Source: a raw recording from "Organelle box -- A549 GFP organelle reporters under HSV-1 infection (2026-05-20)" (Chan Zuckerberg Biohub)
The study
Live A549 human lung adenocarcinoma cells, each well carrying one GFP-tagged organelle marker, were left uninfected or infected with mCherry-tagged herpes simplex virus 1 (HSV-1) at MOI 3 and imaged on a spinning-disk confocal every 3 h. With this marker there are 16 infected fields (well B4) and 9 uninfected control fields (well A4).

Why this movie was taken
It is one infected field from well B4 in a collection covering several organelle markers; nobody chose it for what it shows. Four panels show the same field. Top left: GFP-tagged VPS35, a marker for retromer/endosomes, as a maximum projection that may not span the cells' whole depth. Top right: label-free phase, one plane. Bottom left: the virus's mCherry, which reports infected cells, one plane. Bottom right: Hoechst (DNA), one plane. There are 8 frames, at 0, 3, 6, 9, 12, 15, 18 and 21 h after virus was added; 0.349 µm per pixel. Cells can move, divide or detach unseen between frames. Fluorescence is shown with gamma 0.7 and fixed contrast, and the brightest parts can saturate. Bleaching, drift and focus are uncorrected. Fields of one well may overlap and are not independent replicates.

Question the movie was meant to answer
Do the VPS35 signal, cell shape, nuclear DNA and viral mCherry change over 21 h after HSV-1 is added, and if so, when and in which cells?

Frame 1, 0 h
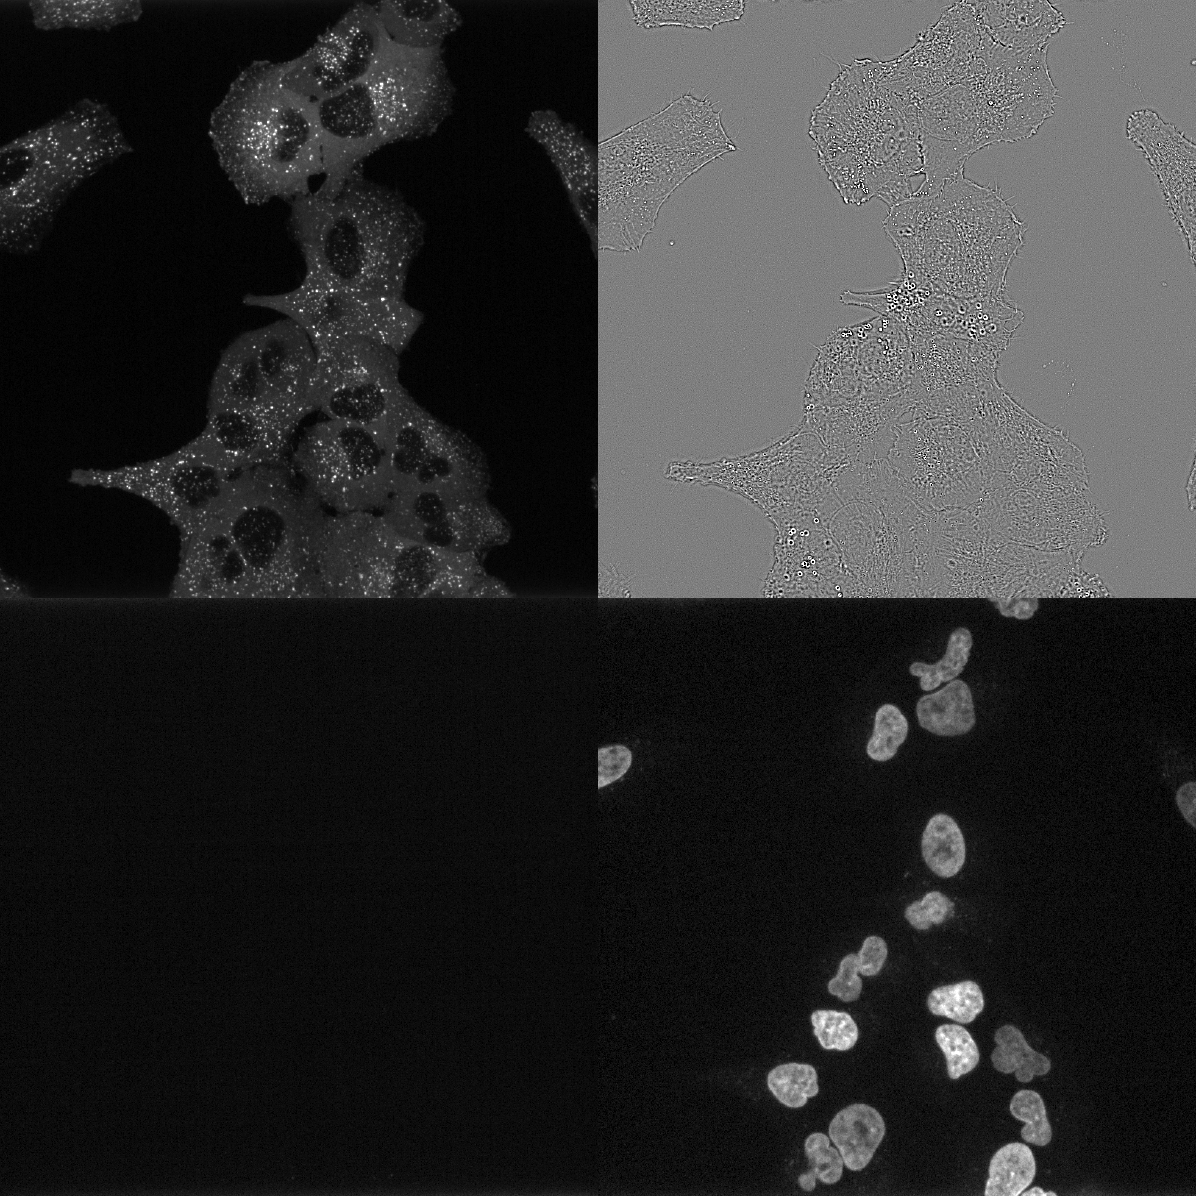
These A549 lung carcinoma cells are sorting membrane cargo through endosomes much as uninfected cells would, and the virus has not yet produced any visible product. VPS35 is the core of retromer, a complex that cycles between cytosol and endosomes and, in other work, returns receptors and other cargo to the Golgi or plasma membrane. Both pools show here: GFP-VPS35 forms many separate puncta over a diffuse cytosolic haze and is largely excluded from nuclei. Puncta are scattered in most cells but crowd beside the nucleus in a few at the top of the island, probably where endosomes gather near the microtubule-organizing centre.

HSV-1 is known to deliver its genome to the nucleus, replicate there, and later use host membranes for envelopment, so the experiment can ask whether endosomes, chromatin and cell shape change as viral genes switch on. The mCherry panel is empty, as expected before expression; it cannot tell us which cells have taken up virus.

The cells are flat, spread and mostly joined in one island, some extending processes. Hoechst shows textured interphase chromatin with no mitotic figures. Several nuclei are already lobed or kidney-shaped, and a few cells already hold phase-dense vesicles, so neither feature alone can later be credited to infection.

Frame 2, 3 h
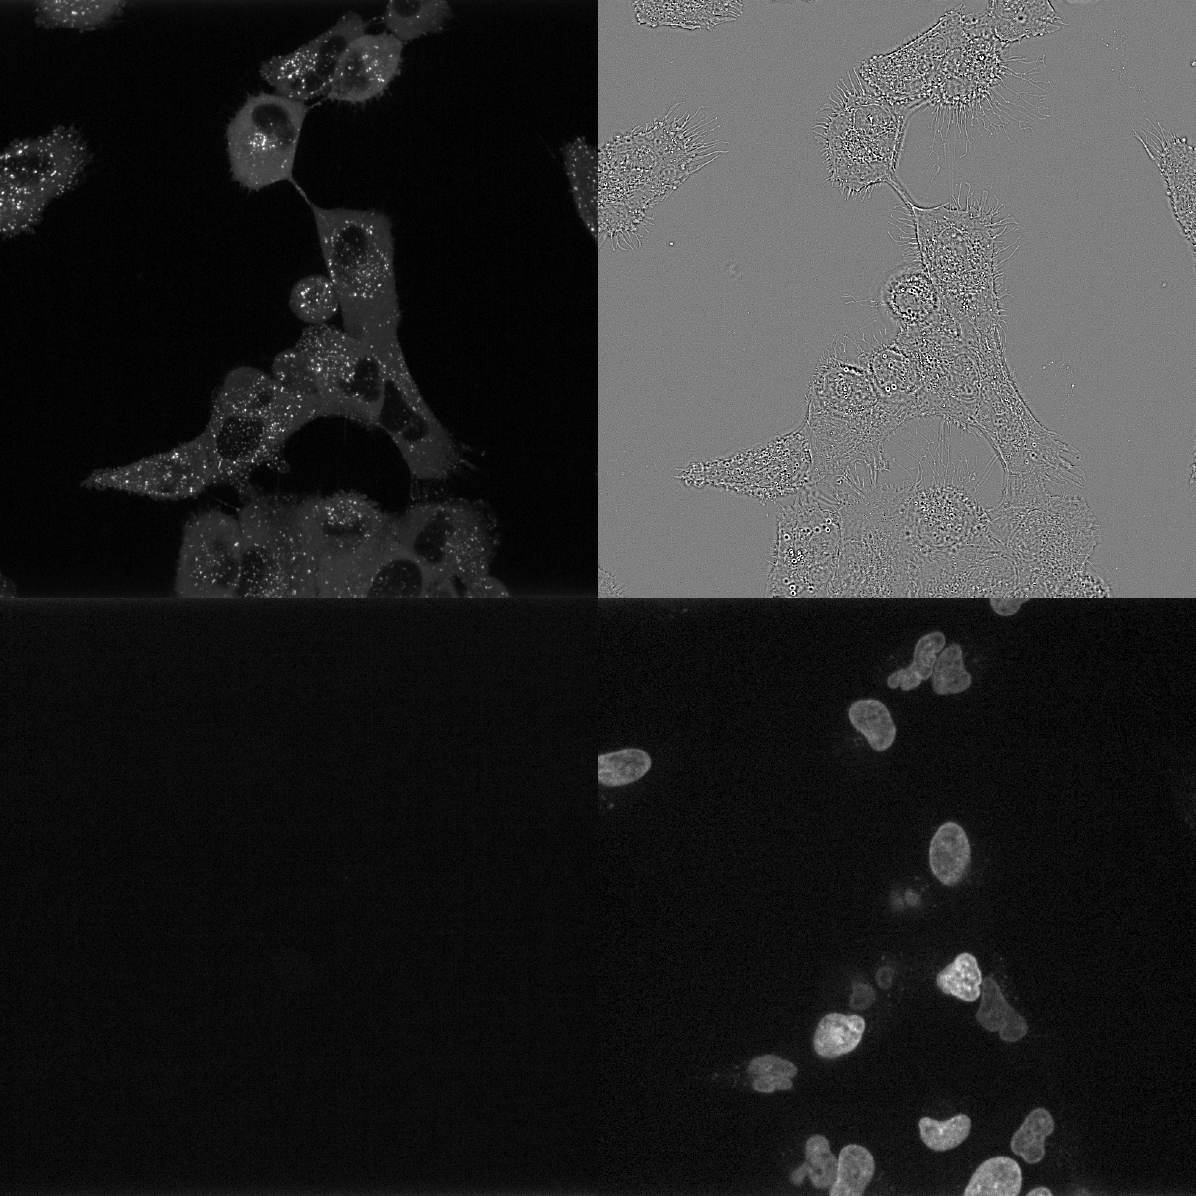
The cells are pulling in their margins and partly losing contact with one another, just as viral expression becomes barely detectable in one of them. The island has opened into gaps, thin bridges still join some cells, and phase shows fine retraction fibres where spread edges used to be; the cells cover about a third less area than at 0 h. One vesicle-bearing cell in the middle has rounded up. Its Hoechst signal is faint and fragmentary, probably because the nucleus has risen out of the single plane, so this is not evidence of DNA loss.

The contraction is probably a response to the virus, through weakened adhesion or increased tension: three uninfected fields spread slightly over the same 3 h, while two other infected fields shrank as this one did. The control is another well, so a handling difference is not fully excluded. Only one small rounding cell carries a trace of mCherry, a few percent of what strong cells reach within hours, so most cells contract before their own expression can be seen.

Retromer endosomes persist. In a few retracted cells, VPS35 puncta now sit near the nucleus while the periphery keeps mostly diffuse signal, perhaps through inward transport or simply cell shrinkage. Several nuclei look dimmer and smoother, but uninfected nuclei lose nearly as much Hoechst brightness over this interval, so most of the dimming is probably fading rather than viral remodelling.

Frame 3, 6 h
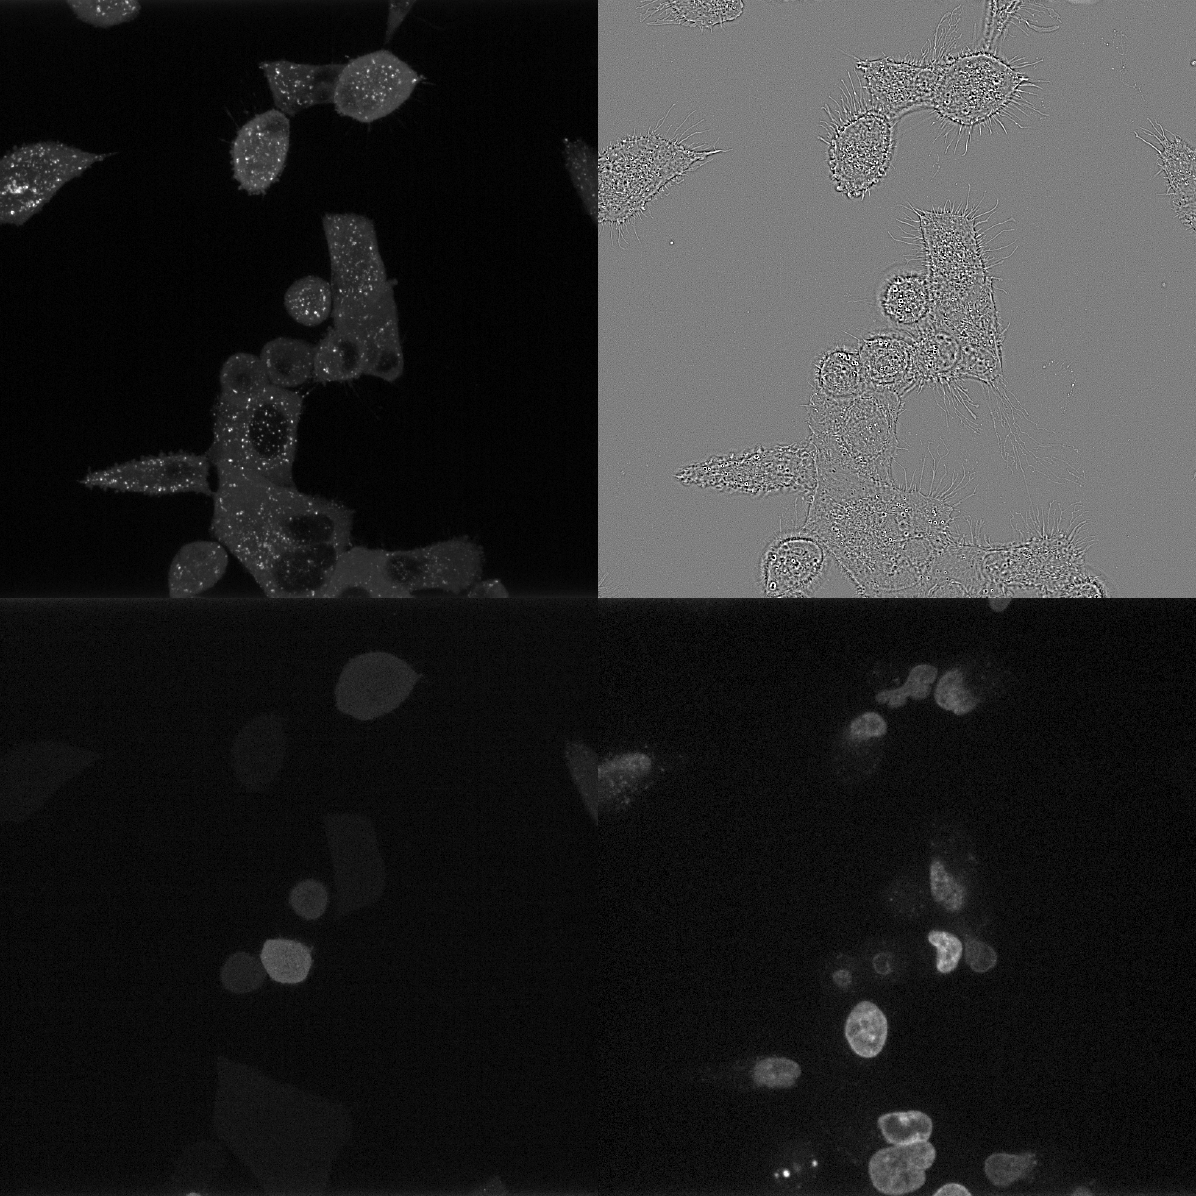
Viral gene expression has become detectable in many cells, unevenly from cell to cell. mCherry fills a small rounded cell in the middle most strongly, the same cell that carried a trace at 3 h. It is moderate in its two rounded neighbours and the large upper cell, and faint in several others, including a still-flat cell below. The spread probably reflects different genome doses or expression start times; in other work, onset under a common infection protocol also varied by more than 3 h between cells [PMC5671993].

Contraction has gone further, leaving about half the area covered at 0 h, but does not track mCherry strictly: the spindle-shaped cell is narrow without clear signal, and the cell that withdrew its long lower process, leaving retraction fibres, is also near background. These cells may be below detection, or respond to something other than their own infection.

Retromer endosomes persist as dispersed puncta in positive and negative cells, though they are sparser per cell area than at 0 h; one faintly positive cell at the left edge has a bright juxtanuclear cluster. The brightest mCherry cell has mostly diffuse VPS35, but one cell cannot establish endosome loss.

Its small Hoechst ring could mean chromatin displaced by viral replication compartments, or simply a slice through a raised nucleus, since a similar ring was there at 3 h when expression was barely detectable. The flat cell is more informative: one of the two nuclei within its mCherry outline has a bright rim around a dim interior although the cell stays spread, so tilting is a less likely cause. Several other weakly positive cells have smaller, blurrier nuclei, probably partly tilted out of plane as they contract.

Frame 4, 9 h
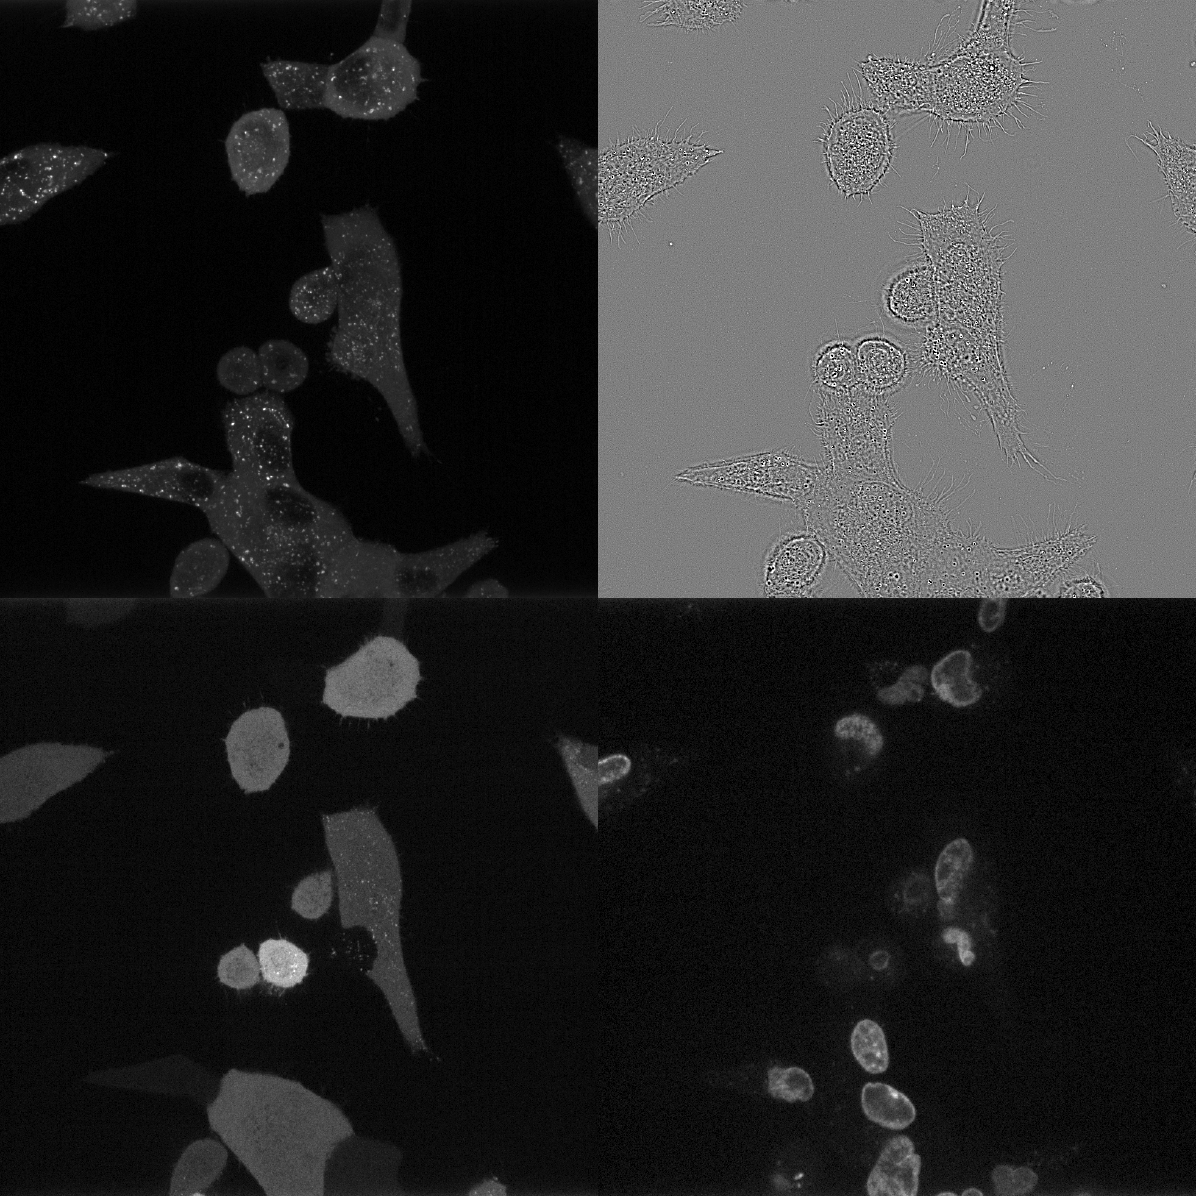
Viral gene expression is now accelerating across most of the field: mCherry has risen steeply in cells that were faint at 6 h, including the two upper cells, the left-edge cell and the large flat cell below. The spindle-shaped cell is now faintly positive, so some contracted cells were probably just below detection. A few cells remain near background, including the narrow one above the flat cell.

Two cells of the column now share one viral signal. At 6 h mCherry filled only the upper cell and the lower one, which had withdrawn its process, was at background; now the same level runs without a boundary from the top of the column into a re-formed long process at its foot, and no separate negative territory is left for the lower cell. Fusion of the two would explain this, but the upper cell may have crawled over its neighbour, or the neighbour may have switched on by itself. The small cell beside them stays a dark, sharply bounded patch.

Expression does not require rounding, since the flat cell stays spread. Its nucleus and that of the large upper cell show a brighter Hoechst rim around a dimmer interior, consistent with replication compartments pushing chromatin outward, though the single plane also matters.

VPS35 puncta persist, but the left-edge cell's juxtanuclear cluster is gone, through dispersal or movement. mCherry puncta in the elongated cell, and in its otherwise negative neighbour, could be viral material or endocytosed debris; uninfected fields lack such puncta, so ordinary autofluorescence is less likely.

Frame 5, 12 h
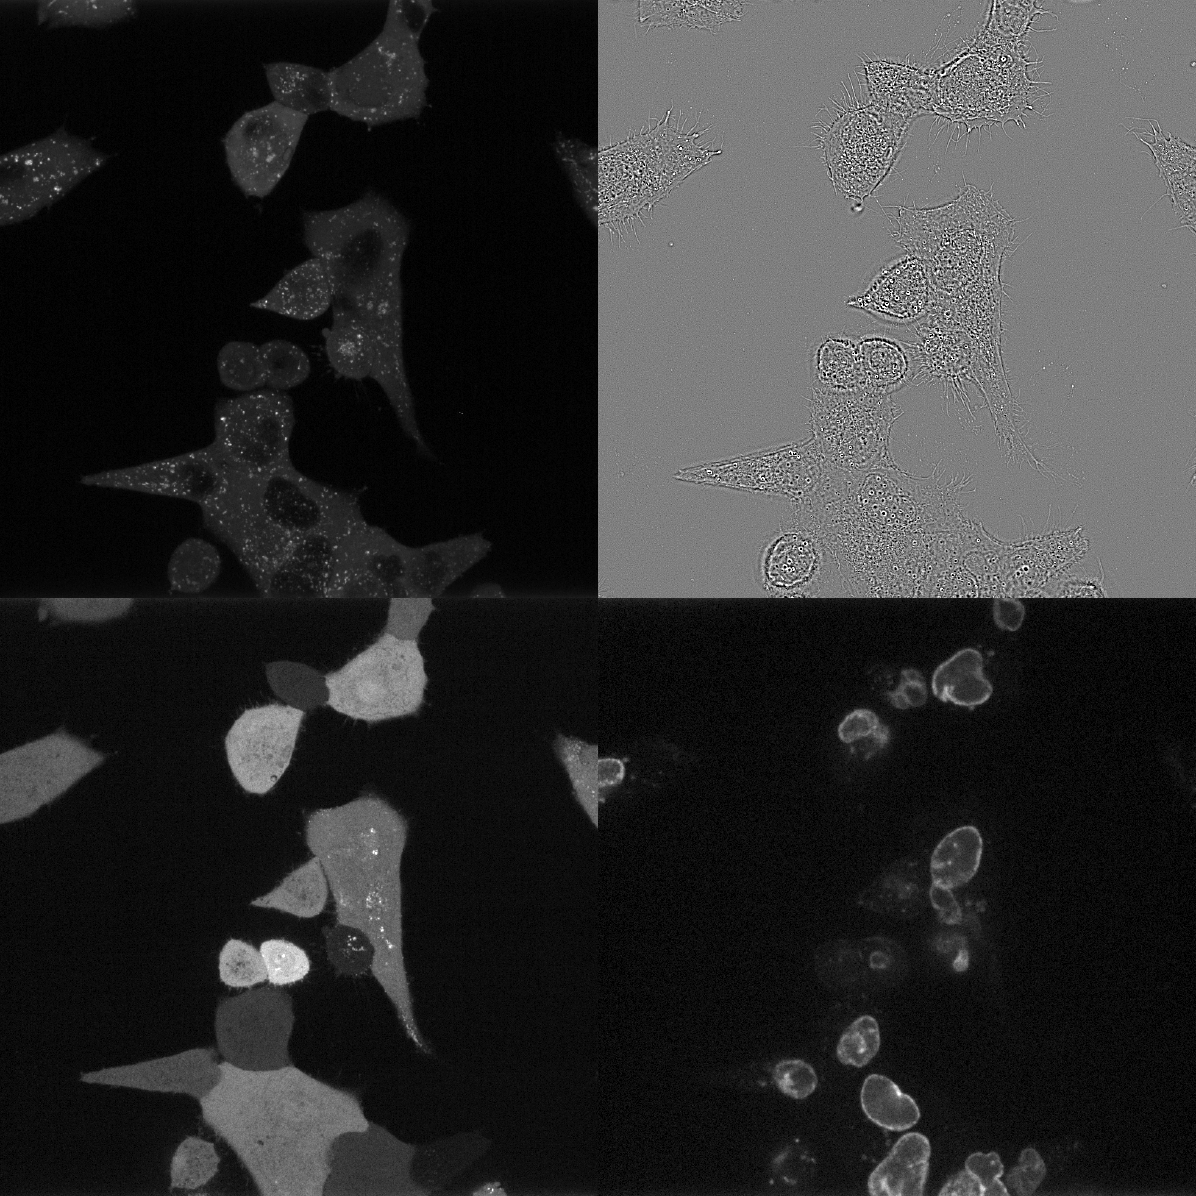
Viral gene expression now reaches nearly every cell in the field. Cells near background at 9 h, including the one above the flat cell, the small one between the two upper cells and the elongated cell's neighbour, carry weak diffuse mCherry, while earlier expressers brighten. These late cells could be slow primary infections or early secondary spread; timing alone cannot decide.

Chromatin is increasingly pushed to the nuclear edge: in the large upper cell, elongated cell and flat cell, Hoechst outlines a thin rim around a dim interior, strengthening the case for expanding replication compartments.

Contraction is not one-way. The upper oval cell has spread to meet its neighbour, and the round cell beside the elongated one has extended a pointed process.

Retromer is reorganizing in some cells: the upper oval cell's VPS35 puncta have gathered into fewer, larger patches. The elongated cell's mCherry puncta have coarsened and gathered centrally; in its neighbour they lie near a VPS35 cluster, probably reflecting inward traffic, although their contents remain unknown.

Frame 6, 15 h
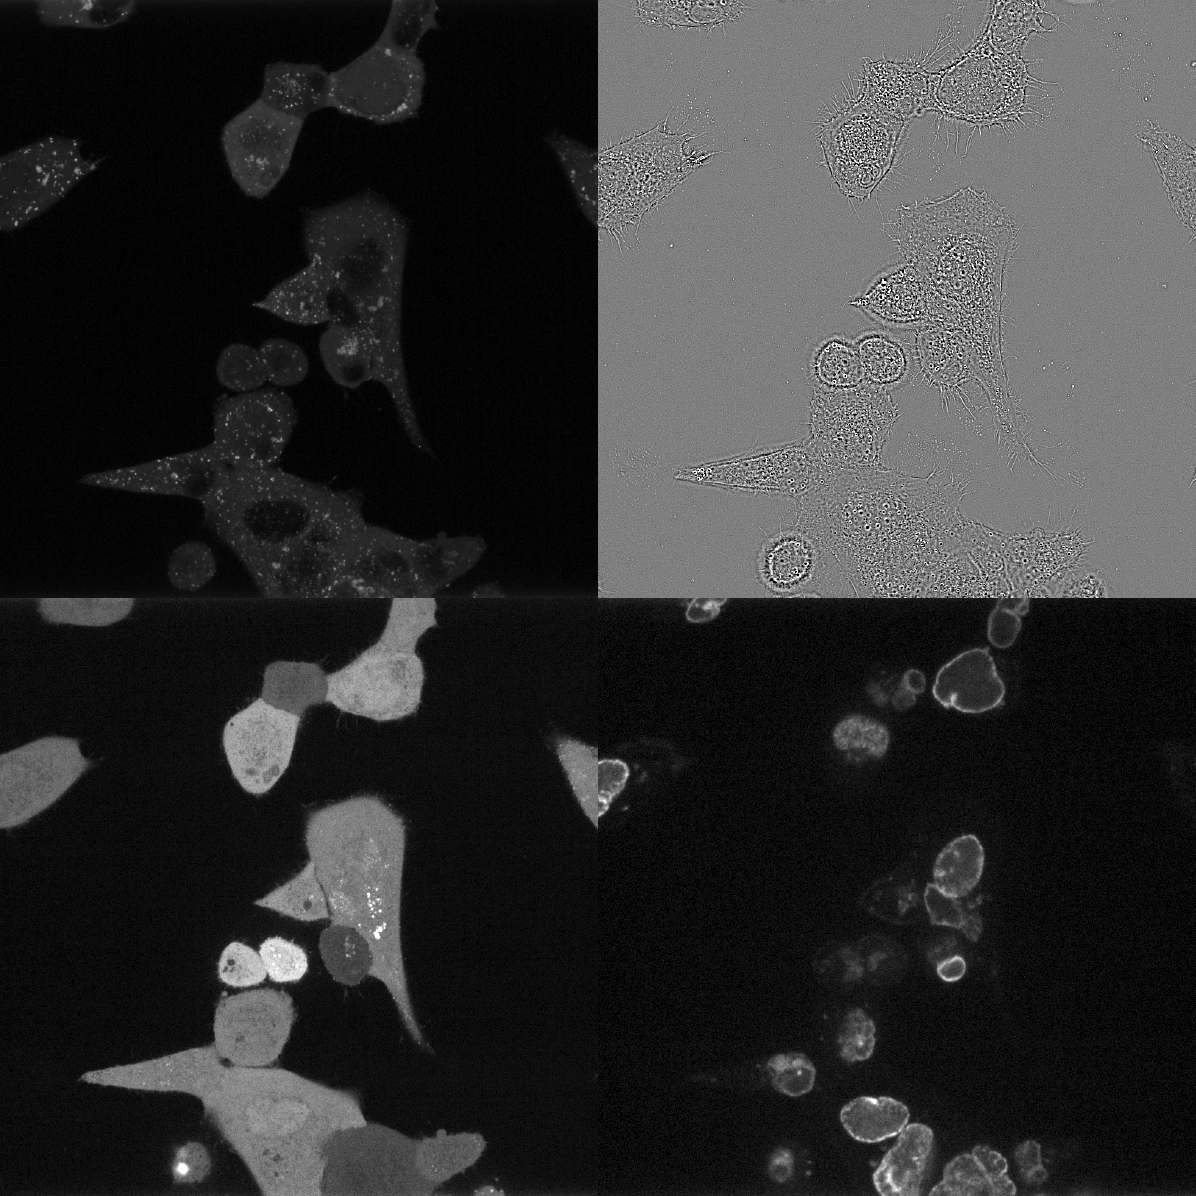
Late-expressing cells are now catching up while most of the earliest expressers slow down. mCherry roughly triples in the cell above the flat one and doubles in its tapered neighbour, but rises only about 10 to 20% in the two large upper cells. The elongated cell's small neighbour still lags. This fits staggered starts on a similar course, without separating slow primary infection from spread.

Retromer stays on membranes even in strong expressers, but its distribution has changed. The upper oval cell keeps its VPS35 patches, now gathered close beside the nucleus. The large upper cell keeps few puncta, mostly near its edge, and its diffuse VPS35 is now about as bright over the nucleus as in the cytosol, whereas uninfected nuclei stay dark. A more permeable nucleus could do this, but so could cytosol projected above and below it. Weaker expressers keep puncta, and the small neighbour keeps its juxtanuclear cluster.

The large upper nucleus is now a thin Hoechst rim around a nearly empty interior, and its outline has widened from about 250 µm² at 9 h to 440 µm². Expanding replication compartments would do both; in other cells HSV-1 also pushes chromatin outward and then enlarges the nucleus [PMC6832731]. Part of the gain may be a nucleus settling back into the plane. The oval cell's rim has become mottled, possibly a different slice. mCherry-excluding vacuoles have appeared or enlarged in several positive cells, suggesting membrane swelling of unknown origin, and the detached round cell beside the flat one now holds an intensely bright mCherry body.

